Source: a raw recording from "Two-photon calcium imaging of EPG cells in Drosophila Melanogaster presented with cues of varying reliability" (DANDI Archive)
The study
The authors image EPG neurons, the head-direction (compass) cells of the Drosophila central complex, while head-fixed flies walk on an air-supported ball with a visual stripe and/or wind as direction cues. They ask how cue reliability shapes the head-direction signal and how cues are combined and learned.

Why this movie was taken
It is one recording of many, from a final block with a bright stripe as the only cue, in closed loop (it moves with the fly's own turns), after a block pairing stripe and wind. Adult female, fly 44, 60D05/GCaMP7f; brighter means more calcium. The protocerebral bridge runs across the frame; each half maps the full circle of directions. Top: fluorescence, mean of 12 planes, so depth is lost. Bottom: same view, rise above each pixel's 20th percentile, smoothed; leftover brain movement can also show. 183 frames over 0 to 59.49 s (about 0.33 s each, 3 volumes averaged); rigid motion correction, fixed contrast, no scale. Excerpt: the stretch with most turning among three random ones. Heading (cumulative degrees): 0 to 3 s, 0; 4.5 s, -19; 9 to 28.5 s, -1 to 5; 36 s, -45; 37.5 to 45 s, -31; 48 s, -27; 51 s, -109; 54 s, -136; 57 s, -234; 58.5 s, -239.

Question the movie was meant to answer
Where along the bridge is calcium raised, and does this change over time or in relation to the fly's heading?

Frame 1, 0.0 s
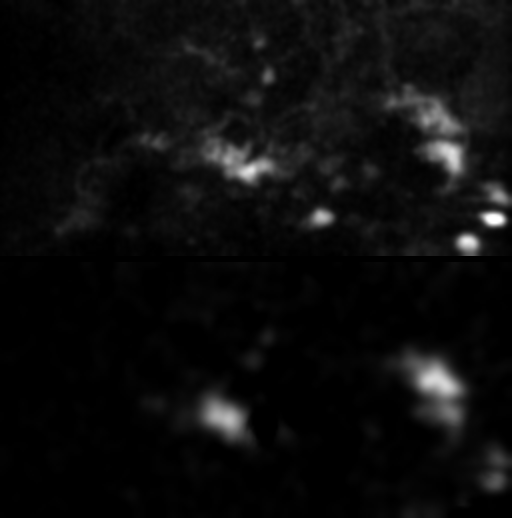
EPG neurons carry the fly's compass. Each one is known to take its dendrites to a wedge of the ring-shaped ellipsoid body and send its axon to one glomerulus of the protocerebral bridge. Other work shows that local excitation and broad inhibition, partly through Delta7 neurons, keep a single activity bump on the ring. PEN neurons shift that bump when the fly turns, and visual ring neurons anchor it to cues through plastic inhibition. Because the axons divide between the two halves of the bridge, one bump should appear there twice and both copies should move in the same direction along it (PMC5440168). This recording tests whether they do so as the fly turns with only the stripe for guidance, after training with wind.

At the start, while the fly holds its heading at 0°, the EPG population is already signalling one direction: GCaMP7f calcium is raised near the midline in one half of the bridge and toward the lateral end of the other, as expected for paired copies. The lateral patch has two lobes, probably neighbouring glomeruli. Its outer lobe, and the axons just medial to the first patch, are bright in raw fluorescence but show little rise. That does not make them silent: the rise is taken above each pixel's 20th percentile, which hides axons active for most of the clip, so both probably belong to the bump. The compact round spots below the bridge are probably EPG cell bodies.

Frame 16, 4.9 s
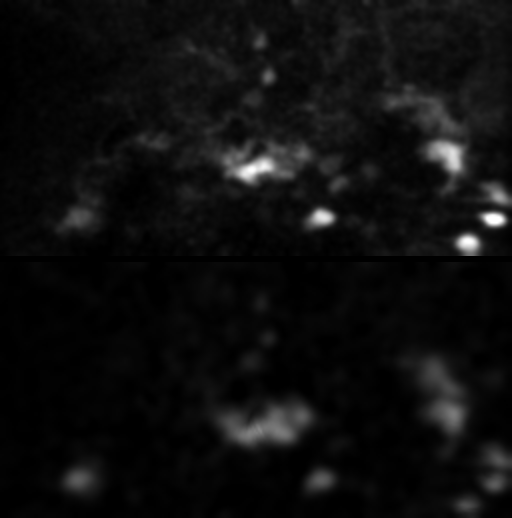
The compass bump holds still while the fly does, then steps along the bridge as it turns. Up to 3.3 s, with heading at 0°, both copies stay in place, as a stable attractor would. From 3.6 s, one copy spreads toward the midline while the other shifts weight to its more lateral lobe, so both move the same way along the bridge. At 4.9 s calcium spans the midline and has also risen at the far lateral tip of the first half. This is the wrap-around expected when each half maps a full circle: activity leaving one end re-enters at the other. Heading reaches -19° at 4.5 s, so turn-driven PEN input probably pushes the bump, with the moving stripe as another possible drive. The bump moves about 50°, roughly one glomerulus and more than the fly turned.

The bump is broader, probably because calcium is falling in the old EPG neurons while it rises in their neighbours. It looks weaker mainly because it has moved onto axons whose steady activity is subtracted as baseline; total bridge fluorescence hardly changes. A round spot below the bridge also brightens, supporting its identity as an EPG cell body.

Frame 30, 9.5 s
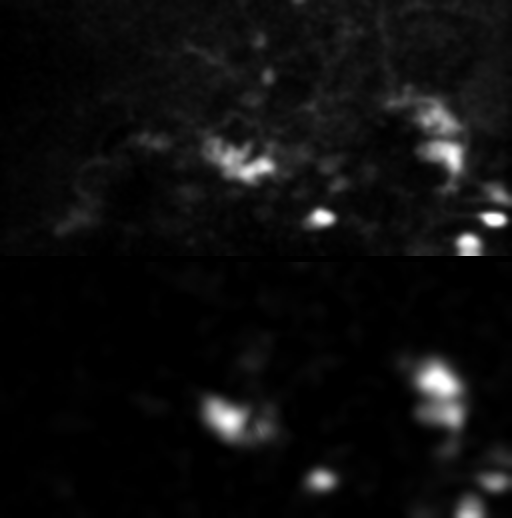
The EPG compass follows the fly out and back: after holding the shifted direction for about two seconds, the bump returns near its starting place, as heading goes from -19° at 4.5 s to about 0° by 9 s. Until 7.2 s, calcium concentrates at the midline, the far lateral tip of the first half stays raised and the more medial lobe of the opposite patch fades. From 7.8 s all this reverses: activity moves off the midline into the first half, that medial lobe brightens again and the lateral tip goes dark. Both copies thus move together, and the return argues against random drift. The return is not quite complete: the bump settles about 20°, or half a glomerulus, short of where it began, so a small offset from heading has built up. Turn signals and the stripe could each drive the return, since closed loop makes them agree.

By 9.5 s the bump is stronger and more compact, probably because activity has settled in one set of EPG neurons. The cell body nearest the midline peaks at about 7.8 s, then dims, suggesting it prefers the shifted direction.

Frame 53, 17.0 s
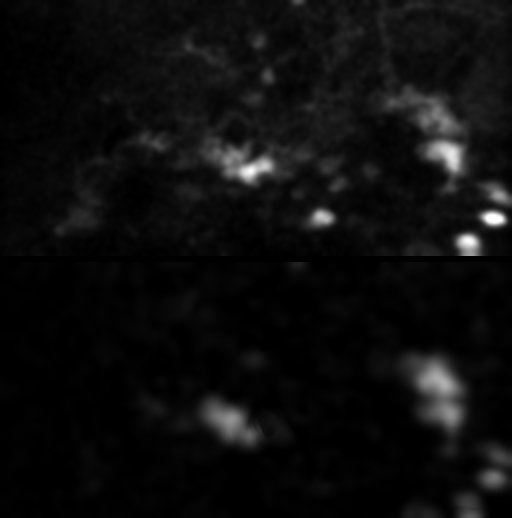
The compass is holding one direction at a slightly lower amplitude. With heading within a few degrees of 0° throughout, both bump copies stay in the same glomeruli from 9.5 to 17 s, as expected if recurrent excitation and inhibition, with a stationary stripe, keep the same EPG neurons active. Calcium falls mostly by about 12 to 13 s, by about a tenth in the glomeruli at the bump's core (beside the midline and at the far end of the opposite half) and by 15 to 20% in the neighbouring patches that stand out as raised. Those patches then sink a little more while the core stays nearly level. The two copies dim together, which suggests a modest shared loss of drive rather than a change in direction. In other work, EPG bump intensity rises with turning speed (PMC5440168), so the stronger bump at 9.5 s was probably boosted by the turn back and relaxed as turning stopped. GCaMP7f decay may add to the early fall, but is probably too fast to explain all of it.

The cell body nearest the midline loses its extra calcium more slowly, reaching a steady level only by about 16 s. This fits its suggested preference for the earlier direction, with calcium probably clearing slowly from the soma.

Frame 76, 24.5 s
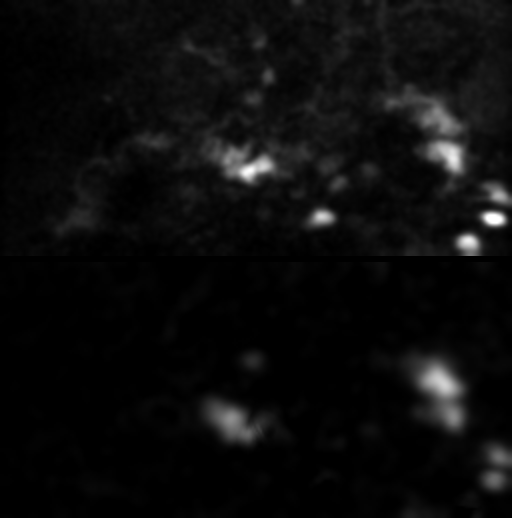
The EPG compass keeps holding the same direction, now for about 15 s, while heading stays within a few degrees of 0°. Both bump copies remain in the same glomeruli at roughly the level reached by 17 s. In the lateral copy the more medial lobe shows the larger rise, but the outer lobe is brighter in raw fluorescence and just as steady, so it is probably active too, its lasting signal subtracted as baseline. That the signal does not keep sinking suggests these neurons receive sustained drive, probably recurrent excitation plus input from the stationary stripe. With the fly this still, the recording cannot separate the two. The steady level also argues against drift or progressive bleaching.

There may be one small wobble: around 21 to 23 s the copy near the midline dims slightly and extends faintly medially, and the cell body nearest the midline brightens weakly. The bump's estimated position stays within about 6°, and the lateral copy shows no matching outward shift, so this is at most a brief broadening, not a new direction.

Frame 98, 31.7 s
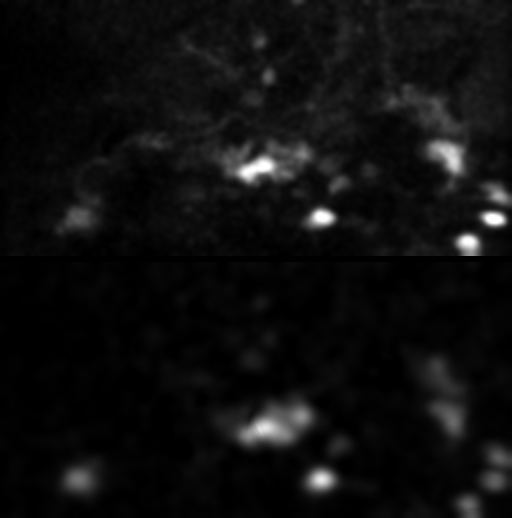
The EPG compass leaves the direction it has held for over 20 s and steps the same way as in the first turn. Both bump copies stay in their glomeruli through 30.4 s. Within the next 1.3 s, one copy moves onto and across the midline, the medial lobe of the opposite patch fades while its lateral lobe persists, and the far lateral tip of the first half lights up. This repeats the wrap-around pattern of 4.9 s, so the paired copies again move together.

Heading goes from 0° at 30 s to -16° at 31.5 s, so bump and fly start this negative turn within about a second of each other, with PEN and stripe input probably pushing the bump. The bump moves about 40°, again further than the fly has turned. The midline is now brighter than during the hold, mostly because the bump has moved onto it: total bridge fluorescence rises only slightly, so any boost from turning is small here.

The cell body nearest the midline, only weakly raised before, brightens sharply with the step, strengthening the idea that it prefers this direction.

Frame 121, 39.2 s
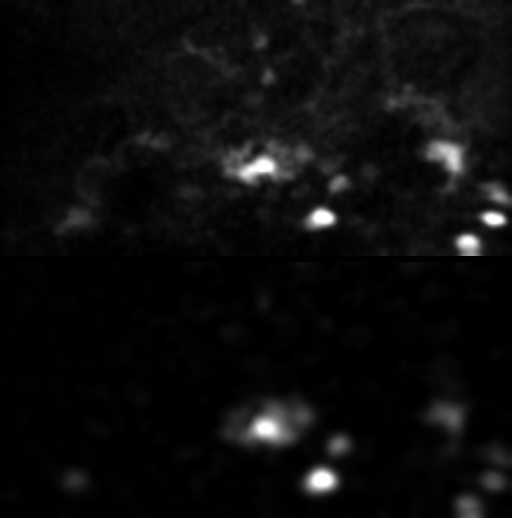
The EPG compass is tracking a larger turn and then a partial correction. From 33.0 to 36.0 s the bump goes further than in the first excursion: the opposite lateral patch loses its medial lobe, its outer lobe dims but stays well active in raw fluorescence, and calcium strengthens on both sides of the midline and at the far lateral tip of the first half. By 37.6 s this partly reverses. The outer lobe recovers, the lateral tip nearly goes dark and the axons just across the midline fade. Heading reaches -45° at 36 s and is back to -31° by 37.5 s, and the bump swings back by about 25° over the same 1.5 s, settling between its old and extreme positions. A small brain movement near 36.3 to 36.6 s blurs the exact turnaround, but the reversal outlasts it.

At 39.2 s, with heading steady, the bump keeps this general pattern but dims at the lateral patch and in the first half beside the midline. This could be the loss of turn-related drive or the start of a small forward shift.

The cell body nearest the midline stays bright and its neighbour has brightened too, perhaps reflecting similar direction preference and slow calcium clearance.

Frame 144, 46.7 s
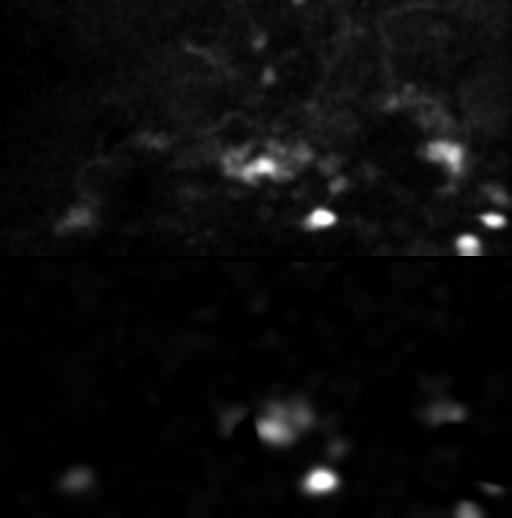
The EPG compass now holds a second direction, with the bump shifted about one glomerulus from its place at 0° and centred at the midline and at the two far ends of the bridge. The outermost glomerulus of the second half is still active in raw fluorescence, though its rise map is almost blank because its long-lasting signal counts as baseline. Calcium at the midline barely changes from 40.5 to 45.4 s while heading stays near -31°, so the network can keep this new direction without turning, probably through recurrent excitation plus the stationary stripe.

Early in the hold the bump shifts slightly. By 41.8 s the opposite lateral patch and the first half's axons beside the midline have dimmed by about a quarter, while axons just across the midline and the far lateral tip of the first half strengthen. A pure loss of gain would dim all of these, so the bump probably settled about 10 to 15° further in the negative-turn direction, though the fly did not turn.

The two cell bodies near the midline stay bright until 45.4 s, which points to ongoing activity more than slow clearance alone.

At 46.7 s cell bodies change unequally for a frame, so the brain probably moved slightly in depth. The gap beside the midline is where axons dip below their baseline, and this single frame cannot be read as a bump shift.

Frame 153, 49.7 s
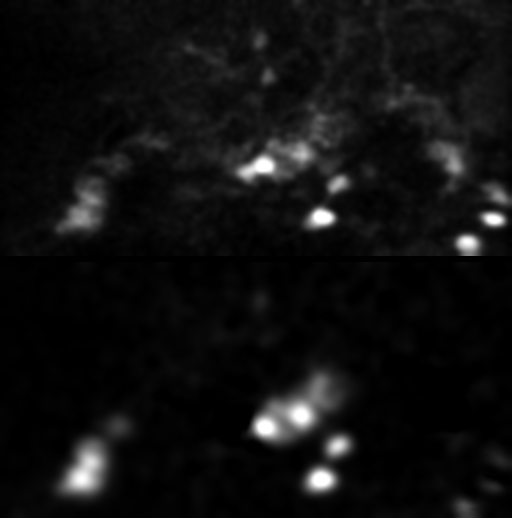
The EPG compass breaks its hold and swings rapidly further in the negative-turn direction. Between 49.0 and 49.7 s, calcium surges at the far lateral tip of the first half and spreads medially, while activity at the midline extends laterally into the second half and the opposite lateral patch loses its rise. Both copies therefore move the same way, and the wrapped-around copy is now strong. Heading goes from -27° at 48 s to -109° at 51 s, so turn-driven PEN input and the moving stripe probably both push the bump. The stronger signal fits a turning boost, while the still-bright midline may include calcium left in EPG neurons active just before.

The lateral recovery seen at 46.7 s now looks at least partly real: it persists at 47.7 s after the gaps clear, then fades by 49.0 s. This fits a small backward shift as heading eased from -31° to -27°.

The second cell body near the midline brightens with the swing, suggesting it prefers this further direction.

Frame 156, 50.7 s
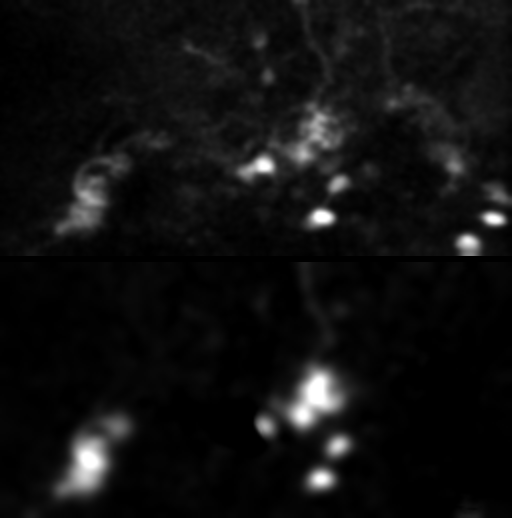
The EPG compass makes the main part of its swing within a fraction of a second, then slows in its new direction while the old one empties. The fastest change comes by 50.0 s, when calcium surges in the second half just beyond the midline. The copy in the first half shifts weight medially from its lateral tip, and a still more medial glomerulus gradually brightens. Both copies thus move the same way during the turn from -27° at 48 s to -109° at 51 s.

The far lateral glomeruli of the second half, active since the start of the recording, collapse to near the lowest level seen so far by 50.7 s. The old midline glomeruli dim more slowly over the same time. Delta7-mediated inhibition and loss of excitation probably shut both down, with GCaMP7f decay stretching out the fall. Both nearby cell bodies stay bright even so, consistent with slow somatic calcium clearance.

From 50.3 s, a thin neurite leading away from the newly active glomeruli shows raised calcium. It is probably an EPG axon arriving from the ellipsoid body, visible now because its neurons have joined the bump.

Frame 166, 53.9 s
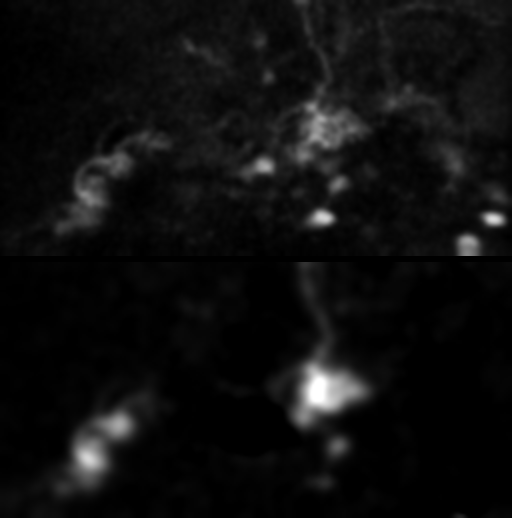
The EPG bump takes one more short step in the negative-turn direction, then holds. By 51.6 s, calcium in the second half extends laterally into the next axons, while in the first half the lateral tip fades and the more medial glomerulus strengthens, so both copies again move together. After that the pattern barely changes until about 53.6 s, apart from some dimming in the first half. Heading is -109° at 51 s and -105° at 52.5 s, so this step came as the fly stopped turning, probably as calcium caught up with the swing. The bump has now moved about 165°, well ahead of the fly. The next turn, to -136° at 54 s, has hardly begun to show.

The old midline axons lose much of their rise by 51.6 s. The cell body nearest the midline fades more slowly, taking about three seconds from the swing to fall halfway and still dropping at 53.9 s, which supports slow somatic clearance after its neuron leaves the bump. Cell bodies at the lateral end of the second half, bright until now, lose about a third of their fluorescence, as expected if their neurons also served the old direction. The second cell body near the midline dims too but stays partly raised, so it may still prefer a direction near the new one. The neurite leading from the active glomeruli brightens, consistent with axons of the newly recruited EPG neurons.

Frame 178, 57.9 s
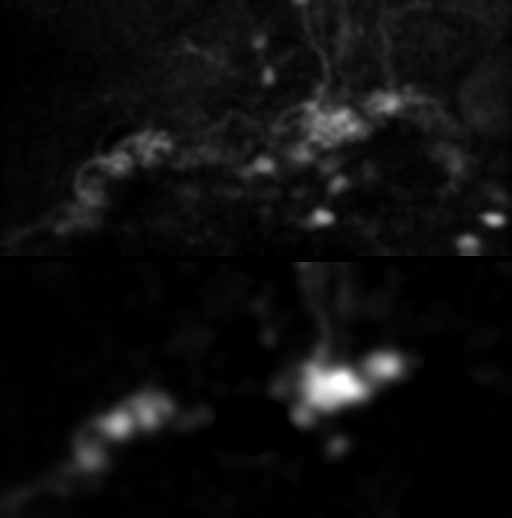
The EPG compass moves on again in the negative-turn direction, but in stages. From 54.6 to 55.9 s, calcium in the second half shifts laterally and a new glomerulus joins, while in the first half weight moves from the lateral glomerulus to more medial ones. At 56.2 to 57.2 s both copies partly back up: the lateral glomerulus re-brightens and the newly recruited one weakens. By 57.9 s both advance again, and the new glomerulus is strong.

Heading goes from -136° at 54 s through -195° at 55.5 s to -234° at 57 s, about two glomeruli's worth. The bump's centre moves only about one, much of it after 57 s, and its retreat comes while heading is still going forward. It moves less than the fly in this turn, but it started well ahead: since the beginning it has moved about 230°, so it is now roughly level with the fly's total turn. The stripe may be pulling a bump that had run ahead back into register, though previous EPG neurons staying active would also slow it. A bump this broad makes the shift hard to measure.

The second cell body near the midline stays raised for most of this time, so it probably prefers a direction inside the current bump. The one nearest the midline keeps falling to its lowest level so far, in line with slow clearance.

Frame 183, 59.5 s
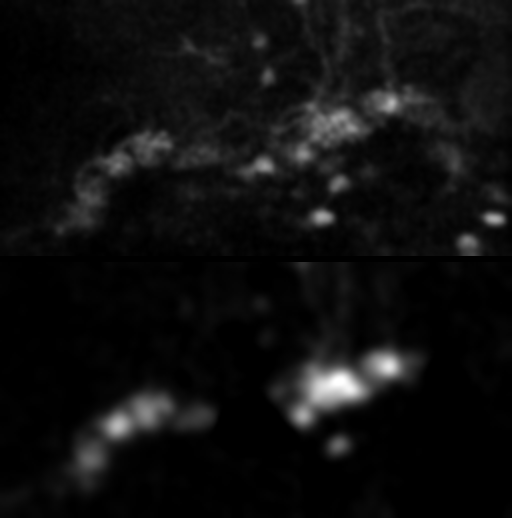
The EPG compass makes one last small advance in the negative-turn direction and then holds. By 58.2 s, calcium rises further in the newly recruited lateral glomerulus of the second half and in a faint glomerulus at the medial edge of the first half's copy, so both copies again shift the same way. The pattern then stays nearly fixed to 59.5 s. Heading is already -234° at 57 s and only -239° at 58.5 s, so the bump was probably finishing a late response, with GCaMP7f kinetics adding to the delay. Its centre ends about 240° from where it began, close to the fly's own total turn. The previous glomeruli remain strongly active, so the bump is broad, close to four glomeruli in each half against two to three earlier.

The neurite leading from those older glomeruli dims, while fainter neurites nearer the newly recruited glomerulus brighten, perhaps as drive passes from one set of EPG neurons to the next. The second cell body near the midline brightens by 58.8 s, supporting a preference within the current bump.

Over the recording, the paired bump holds when heading holds and moves with most turns. Single steps are out of proportion, but the whole displacement matches the turn; the stripe's role cannot be separated from turn signals here.

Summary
EPG neurons hold the fly's heading as a calcium bump, which the bridge carries as two copies. Other work attributes its stability to recurrent excitation and broad inhibition, its shifts to PEN turn signals, and its anchoring to visual ring neurons; this movie shows only the EPG calcium. With heading near 0°, the bump lay near the midline in one half and laterally in the other. It stepped to the midline and a far lateral tip during a small turn (3.6 to 7.2 s), then returned by 9.5 s to within about 20° of its start. It held there at slightly lower amplitude until 30.4 s. A new negative turn moved it back to the midline by 31.7 s; it went further, partly reversed by 37.6 s as the fly turned back, then held until about 46 s. From 49.0 to 50.0 s it swung to the lateral part of the first half and just beyond the midline in the second, and the second half's lateral glomeruli, active until then, emptied. Further steps came by 51.6 s and from 54 to 58.2 s, leaving several neighbouring glomeruli active at 59.5 s.

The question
Calcium is raised in one patch per half of the bridge, and both patches move the same way, wrapping between the midline and the lateral tip. Position clearly changes over time: compare 17.0 s (steady heading) with 39.2, 50.7 and 59.5 s. The rise map understates the first 49 s, because glomeruli active for most of the clip, beside the midline and at the second half's lateral end, are partly subtracted as baseline. The movement is related to heading: holds and turns match, 4.9 to 9.5 s shows an out-and-back return, and the final displacement (about 240°, from 190 to 250° depending on the measure) is close to the fly's -239°. Single steps fit less well. The -19° turn moved the bump 50 to 65°, it sat further along than the fly from 31 to 55 s, and the last 98° moved it only about 60°. Headings are sampled every 1.5 s, small brain movements disturb 36.6 and 46.7 s, and closed loop cannot separate stripe from turn signals.

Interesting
1. The bump overshoots small turns, then moves too little in the last one and ends near the correct total, broad at close to four glomeruli per half. The stripe may pull a bump that has run ahead back into register, or the map along the bridge may be uneven. Fairly sure of the final match and width, less of single step sizes. Test: fit bump position and width against heading over many turns, in darkness and with stripe jumps.

2. Bump amplitude falls after turning stops, by about a tenth in the core glomeruli and 15 to 20% in their neighbours, then mostly levels off for over 10 s. Movement or arousal may set a gain separate from direction, with a floor from recurrent or visual input. Fairly sure of the fall, not of its cause. Test: compare long stops with the stripe on and off, or silence PEN neurons.

3. Individual cell bodies appear direction-selective, and the one nearest the midline takes about three seconds to lose half its signal after the 49 s swing, roughly two seconds later than its presumed axons. Lateral cell bodies fade over the same seconds. This could reflect slow somatic clearance or persistent firing. Moderately sure; somata and axons are not matched. Test: label single EPGs, and record voltage with calcium.

